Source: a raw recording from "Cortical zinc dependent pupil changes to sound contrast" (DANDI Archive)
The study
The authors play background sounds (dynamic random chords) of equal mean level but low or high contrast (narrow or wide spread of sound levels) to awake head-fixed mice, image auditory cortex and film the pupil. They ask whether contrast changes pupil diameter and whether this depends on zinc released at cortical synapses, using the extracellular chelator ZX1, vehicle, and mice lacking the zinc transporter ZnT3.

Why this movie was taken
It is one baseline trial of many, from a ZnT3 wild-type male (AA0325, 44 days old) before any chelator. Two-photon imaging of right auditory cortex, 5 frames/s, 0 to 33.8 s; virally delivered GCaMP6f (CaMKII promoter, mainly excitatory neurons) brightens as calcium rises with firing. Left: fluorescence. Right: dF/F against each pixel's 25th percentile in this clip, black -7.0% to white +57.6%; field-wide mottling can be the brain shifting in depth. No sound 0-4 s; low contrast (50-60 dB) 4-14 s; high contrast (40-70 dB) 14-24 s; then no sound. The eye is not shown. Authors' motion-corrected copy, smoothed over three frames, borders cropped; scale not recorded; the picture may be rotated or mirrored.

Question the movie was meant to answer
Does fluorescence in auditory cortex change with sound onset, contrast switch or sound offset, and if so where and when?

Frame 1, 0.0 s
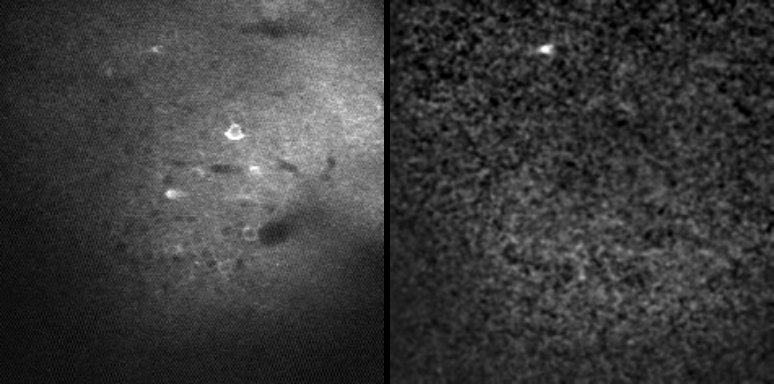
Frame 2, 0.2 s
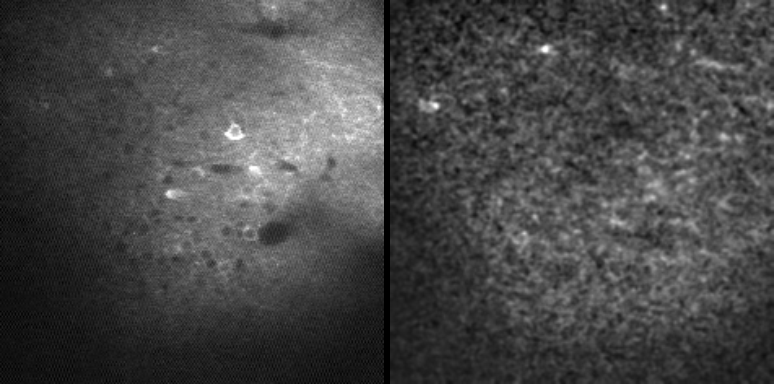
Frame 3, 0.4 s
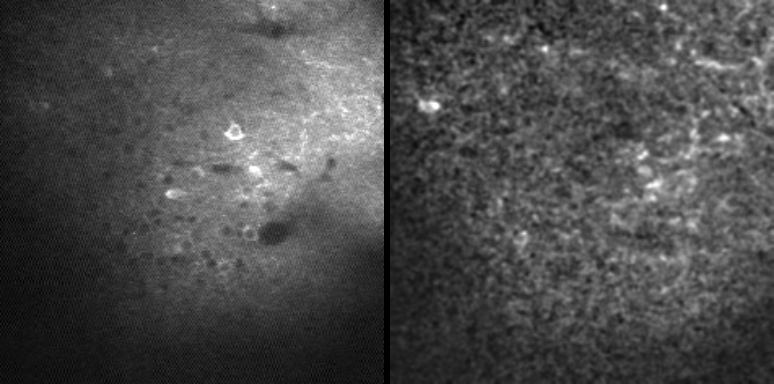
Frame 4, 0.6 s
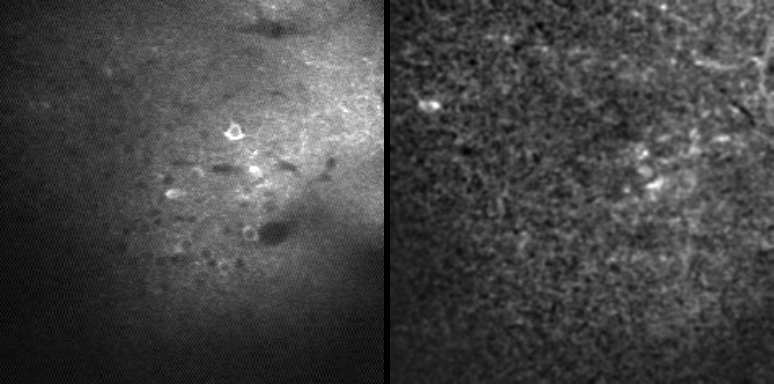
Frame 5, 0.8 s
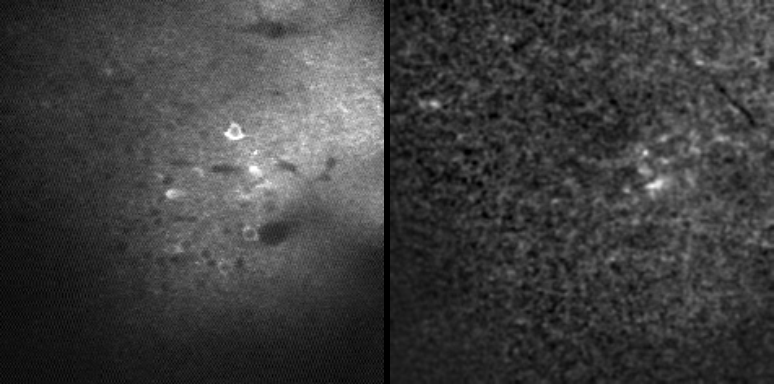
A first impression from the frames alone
The dark streak before sound may be the negative image of a fibre that comes into view at sound onset. From 0.6 to 3.2 s the thin negative dF/F streak runs along nearly the same diagonal as the bright straight fibre seen in the fluorescence through most of the sound. The fibre is not distinct in the sampled frames before sound. Fine fibres appear and the streak is gone at 4.2 s. The fibre is seen in most sampled frames from 5.6 to 24.0 s, loses definition by 25.0-25.2 s, and small dark dashes return nearby at 27.0 s. If the fibre is part of each pixel's baseline, its absence would read as a negative streak, with no vessel needed. My inference is that this edge of the field may sit at a slightly different depth with sound than without, perhaps through posture or muscle tone. That would confound slow dF/F changes at onset and offset. Calcium or membrane dynamics in the fibre itself are less likely, because other fine structures change with it.

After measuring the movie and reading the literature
A nerve fibre brightens while sound plays
In one trial, the dark streak seen before the sound is the negative image of one thin nerve fibre that brightens at sound onset and stays bright for the 20 seconds of sound; nerve activity is the likelier cause, but a small shift in imaging depth is not excluded.

Depth could not be measured directly: there is no z-stack, repeat trial, no-sound trial or second colour. What follows is one fibre in one trial.

The first reader proposed that the dark streak before sound is the negative image of a fibre that appears with the sound, perhaps because the plane shifted. The first half holds. The second is not excluded, but activity in the fibre is likelier.

Seen. The streak lies half an enlarged pixel from the bright fibre, with 92% of rows within 1.5 px. Contrast is 2 ± 14 raw units at 1.0-3.8 s, then 149-187 through sound, then 86-91 to the end. Four of five segments pass half-height at 3.87-4.03 s. The fade after 24 s is slow and incomplete.

Processing. The percentile baseline did produce the dark streak. It did not produce the brightening, which is visible in the fluorescence frames. Three-frame smoothing blurs onset by one frame, and some segments rise slightly earlier than smoothing of a step at 4.0 s allows. Residual lateral shift is at most 0.1 px; the noise pattern shows no step.

Depth, indirectly. Across onset, 56 dark landmarks changed by a median of -1.7%, typical absolute change 5.1% against 6.7% at other times; other movies peaked at 41-84%. Near the fibre, 9 of 13 changed by under 10%, but 4 changed by 15-45% and none lies on the fibre. Edge pixels did not follow its trace beyond null. Against this, texture change was high at 2.2-4.2 s and near 24 s, landmark change at 24 s was above typical (8.2%), and epoch correlations, possibly contaminated, favoured a sound-specific state. A large shift is unlikely; a small one remains possible.

Repeat. One of five other movies (rec_16124261) has a clear neurite: dim before, bright through both contrasts, dim by 24.4 s. Its landmarks changed by about 10% at onset, so only the offset, with neighbours stable, is a clean test. Two more movies are suggestive. Unbiased cluster counts do not clearly exceed chance in the main movie (1 of 7 shifts equals it) or in rec_16124261.

Inferred. Calcium in a thin axon or dendrite best fits the onset and plateau (about 70%); depth alone about 20%. Whether sound or arousal drives it is untested; the pupil returns to baseline while the fibre stays bright. Later changes may include drift.

Nearest opened work: z-motion in small processes (PMC7318612), sound-responsive axons and sustained responses. The source paper could not be read. The useful lesson is ordinary: a percentile baseline draws the resting state of a mostly bright structure as a dark object.

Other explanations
1. Depth step alone (first reader), about 20%. For: boutons under 1 µm brighten or dim over a few microns (PMC7318612), and vessels and nuclei are coarser than a fibre, so stable landmarks rule out a large shift, not a small one; the contrary measurements listed above; fibre changes with mottling at 31-32 s. Against: the texture change peaks before onset rather than at it, stable landmarks at 4 s, offset in rec_16124261 with stable neighbours.
2. Calcium at onset plus slow depth drift setting the residue after 24 s: compatible with everything and included in the 70%. Inference.
3. Arousal or a sound-triggered twitch as the driver of the calcium: not excluded. Pupil is 109% and 104% at 4-8 s, then 96-99% while the fibre stays bright, which argues against a sustained arousal drive. Twitches to sound are known in mice (PMC13326863); body movement is not recorded here.
4. Vessel or gap: rejected, the streak coincides with a bright fibre.
5. Registration or interference: unlikely as the cause.
Remaining about 10%: a chance spontaneous event coinciding with onset in one trial, or something not listed.

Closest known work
Nearest: PMC7318612 (passages read): axial motion of a few microns makes small synapses appear to change activity; vessels serve as an activity-free reference. Same concern and same kind of reference; here no z-volume exists and the vessels are only roughly stable.
PMC5614559 (passages read): sound-responsive thalamic axons and boutons in mouse auditory cortex; 200 ms tones, mainly anaesthetised, thalamic label.
PMC13725235 (passages read): onset, sustained and offset responses in awake mice; cortical imaging and 500 ms sounds; sessions with visible z motion discarded.
PMC5876454 (passages read): same virus and promoter, awake auditory cortex two-photon, somatic ROIs in layer 2/3.
PMC13326863 (passages read): sound-evoked twitches and pupil dilation.
PMC6230796 (passages read): random-chord contrast, electrophysiology under anaesthesia.
Left as new: only the example of one fine fibre bright through 20 s of random chords, in one trial.

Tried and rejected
Template correlations by epoch favoured the first reader: edge and rest were more alike within sound (0.93-0.96) than across to silence (0.90-0.93). An interference pattern fading over the same period may contaminate them, so they were not used as proof either way. Projection on a pre-to-sound template: held-out pre frames gave -0.30 at the edge v -0.96 in training, so mostly not reproducible, though the sign agrees. Pattern power as a motion readout: gradual, no step. All-landmark contrast: spread at onset (quartiles -0.16 to 0.15) barely differs from null (-0.12 to 0.13). Texture difference at onset exceeds both nulls (SD 0.0240 v 0.0170, 0.0198; robust 0.0202 v 0.0160, 0.0177), partly from active cells. Hand-picked neurites were selected on onset, so only later values test them. The strict on-off cluster count is not clearly above null in the main movie (2 v 0,0,2,0,0,0,0) or rec_16124261 (4 v 0-3). Remaining call allowance was kept for filing, so no new measurement was made after review.

